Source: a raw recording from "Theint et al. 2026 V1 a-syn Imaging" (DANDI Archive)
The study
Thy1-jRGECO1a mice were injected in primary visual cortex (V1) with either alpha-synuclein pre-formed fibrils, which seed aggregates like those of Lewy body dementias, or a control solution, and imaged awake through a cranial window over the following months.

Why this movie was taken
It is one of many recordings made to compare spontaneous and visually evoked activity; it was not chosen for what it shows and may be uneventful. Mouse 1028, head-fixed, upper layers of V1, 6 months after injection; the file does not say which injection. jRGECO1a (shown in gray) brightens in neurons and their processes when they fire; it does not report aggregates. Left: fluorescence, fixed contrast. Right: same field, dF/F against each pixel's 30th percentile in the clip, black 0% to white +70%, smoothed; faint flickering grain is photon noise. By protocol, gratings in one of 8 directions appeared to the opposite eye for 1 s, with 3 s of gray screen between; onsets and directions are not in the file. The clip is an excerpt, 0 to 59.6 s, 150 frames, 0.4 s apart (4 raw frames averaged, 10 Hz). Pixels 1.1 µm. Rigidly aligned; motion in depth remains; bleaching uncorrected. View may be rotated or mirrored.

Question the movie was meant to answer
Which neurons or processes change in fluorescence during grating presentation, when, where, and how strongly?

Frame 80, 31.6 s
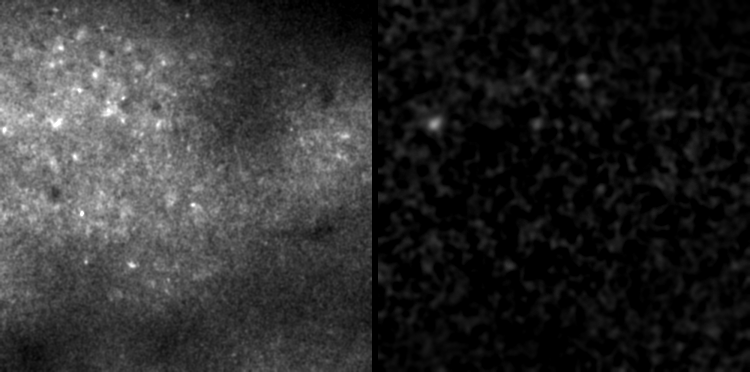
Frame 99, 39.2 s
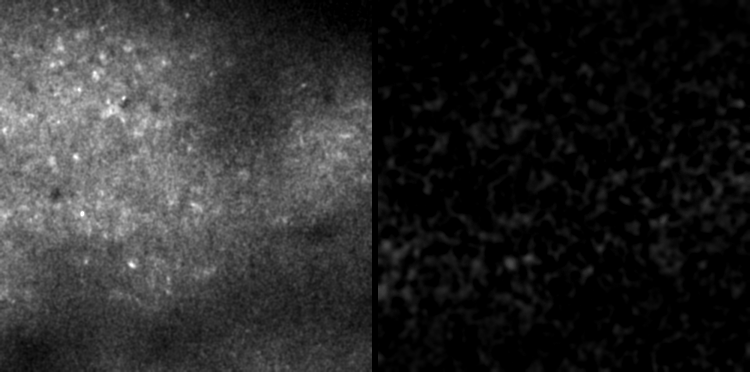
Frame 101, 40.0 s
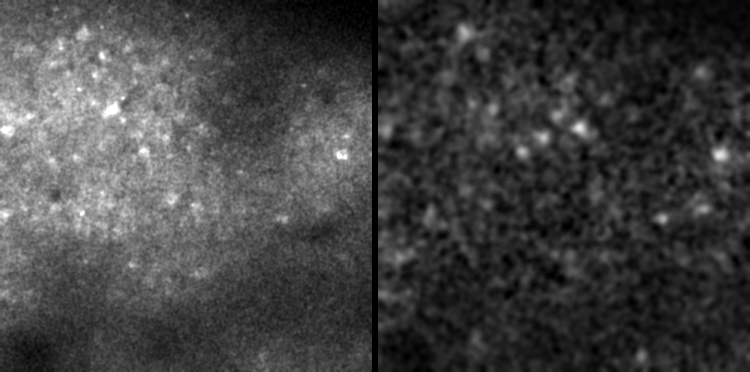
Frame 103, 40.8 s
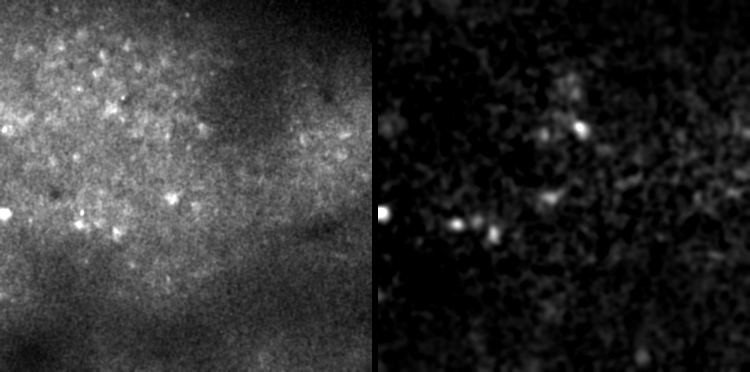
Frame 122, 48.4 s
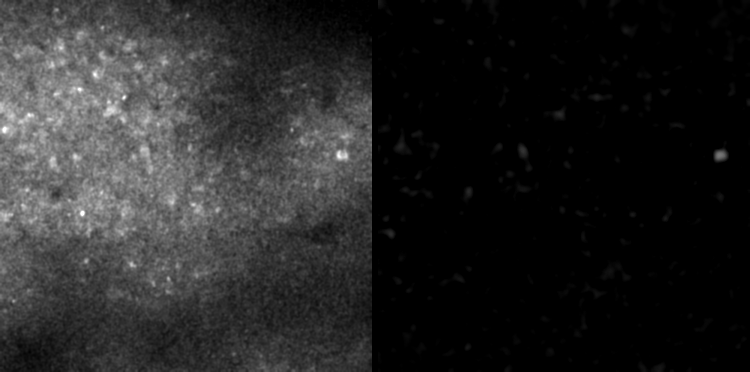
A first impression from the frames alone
A partly recurring ensemble fires at two cycles when the grating-following soma is silent. More than ten soma-sized structures brighten at 55.6 s with local neuropil, while the far patch stays mostly quiet. About seven clustered structures did so at 32.0 s, and at least two of the brightest match in position. Both bursts fall within 0.4 s of a multiple of 4 s, and the central soma gives little in both cycles. Opposed direction preference, competition between local groups through inhibition, or a brain state that favours internal bursts over visual drive could each explain this. Two events cannot separate them, and at 44 s the soma is silent with no burst.

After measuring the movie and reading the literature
Same neighbourhood bursts with and without gratings
In one mouse's visual cortex, a group of cells and the tissue around them flashed together for about half a second once during a grating recording and twice in front of a black screen, so this flash does not need gratings, though its cause is unknown.

Limits first. Stimulus times, behaviour, LFP and injection group are absent, so direction preference, movement and pathology cannot be tested. All strong events come from one mouse, in two 60 s excerpts; rate and exclusivity over a whole session are unknown. The source paper could not be read.

What is seen: three strong bursts, one with gratings and two in front of a black screen, in the same field. At 55.6 s, 27 of 211 structures brighten in one 0.4 s frame, and the upper and left tissue rises about 35%, against 17% in the centre and 10% in the right patch. The burst shares 18 and 17 of its 41 peaks with the two black-screen bursts; chance gives about 1.5 and at most 5. No other grating frame shares more than 4, and among 22,500 frame pairs across the two movies these two rank highest on both map measures. So the burst does not need gratings.

The first reader's pairing with 32 s is weak: 2 of 16 and 4 of 12 peaks recur, and only the second is above chance. The proposed opposition to the grating-following soma is not supported. The soma is weak at 20, 32, 44 and 56 s, but bursts accompany at most two of these, and it was strong at 8 s, so a strict 12 s rule also fails. By file time, the later burst sits in a cycle with a normal soma response.

Could processing have made this? Four raw frames are averaged, which hides order and onset within 0.4 s but cannot produce matching cell positions in two files. Alignment leaves at most half a pixel. The dF/F panel's baseline is biased by bleaching, which I corrected. Excerpting limits counts. Cells decay like isolated transients. Against this, stable puncta dim in one black-screen burst (z -2.6), and the resting image correlates less inside the territory; bright neuropil explains both, but a small accompanying depth shift remains possible.

Cause is inferred. A second, central pattern also recurs across the two movies, at 0.27-0.30, so several local patterns repeat and the ordinary-ensemble reading is favoured. I lowered the interictal-like reading accordingly. The nearest paper opened is PMC8376248, on V1 ensembles recurring in spontaneous and evoked activity. Left as new is only this sharp-edged, neuropil-rich example. PMC5604087 describes brief epileptiform flashes, but wider, more frequent and usually weak or absent in visual cortex. Four other movies, all of other tissue, show no flash as sharply regional.

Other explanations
1. Opposed direction preference: about 5% for frame 140. The footprint fires twice without gratings. The weak 32 s event, whose identity is not settled, could still be visual (untested, no directions or onsets). 
2. Inhibitory competition with the soma: not supported, 5-10%. Weak cycles at 20 and 44 s have no burst. With about 4 weak cycles of 15, two events landing on weak ones by chance is about 6% (inference), suggestive only, and it needs frame 140 to count toward the cycle after it. Black-screen test uninformative: soma inactive (maximum 0.21). 
3. Tilt or depth motion as the whole cause: about 5%. For: puncta dim in frame 60 (z -2.6), and resting-image correlation drops in the upper-left at frame 140 (0.83; mean 0.91, sd 0.014) and frame 60 (0.75; mean 0.91, sd 0.023), as burst cells alone would also do. Against: residual shifts at most 0.4-0.5 px, no pixels below -15%, and event cells fall 0.32 to 0.09 like isolated transients, 0.38 to 0.13. 
4. Movement- or arousal-driven activity: open; no behaviour record. PMC9512619 reports fidget activity as homogeneous across areas, which fits a sharp local edge poorly. 
5. Display or averaging: the right panel understates late activity because of about 20% bleaching; I corrected this from the left panel.

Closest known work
Nearest: PMC8376248 (opened). Same: coactive groups in awake mouse V1 recur in spontaneous and evoked sessions. Differs: groups defined statistically; passages read do not describe a regional flash with neuropil. Left as new: only this example, with its sharp edge and neuropil, in 1 mouse.
PMC5604087 (opened). Same: brief, large, stereotyped epileptiform events visible in two-photon field averages. Differs: above 0.1 Hz (here 3 in about 2 min), large cortical areas, usually absent or weak in visual cortex; Thy1-GCaMP6s line GP4.3, 0/2 mice.
PMC8643497 (opened). Same: awake two-photon after fibril seeding. Differs: S1, pairwise correlation raised only with whisking; here group unknown.
PMC6181368 (opened): Thy1-jRGECO1a half-decay 110-180 ms, fits the fast fall; passages matching my search words describe no aberrant events in these lines.
PMC9512619 (opened): fidget activity, homogeneous across areas.
PMC5223162 (abstract only): induced focal interictal spikes in anaesthetised mouse visual cortex.

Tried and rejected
First ROI detection missed the central soma (a frequently active soma has a large MAD); traced directly instead. A search for other 4 s-locked cells found 0 of 211, but that list lacks the one known case, so it does not count. rec_16235707 did not align to the main field (r at most 0.10 over 8 orientations). 'Negative cells' as proof of defocus: rejected, absolute dF/F there is positive (median 0.13-0.25). Within-clip bandpassed recurrence, frames 82 and 140, is only 0.13, although pair sd is 0.031. My earlier wording that the soma is weak at every third cycle was too strong, since 8 s is strong.

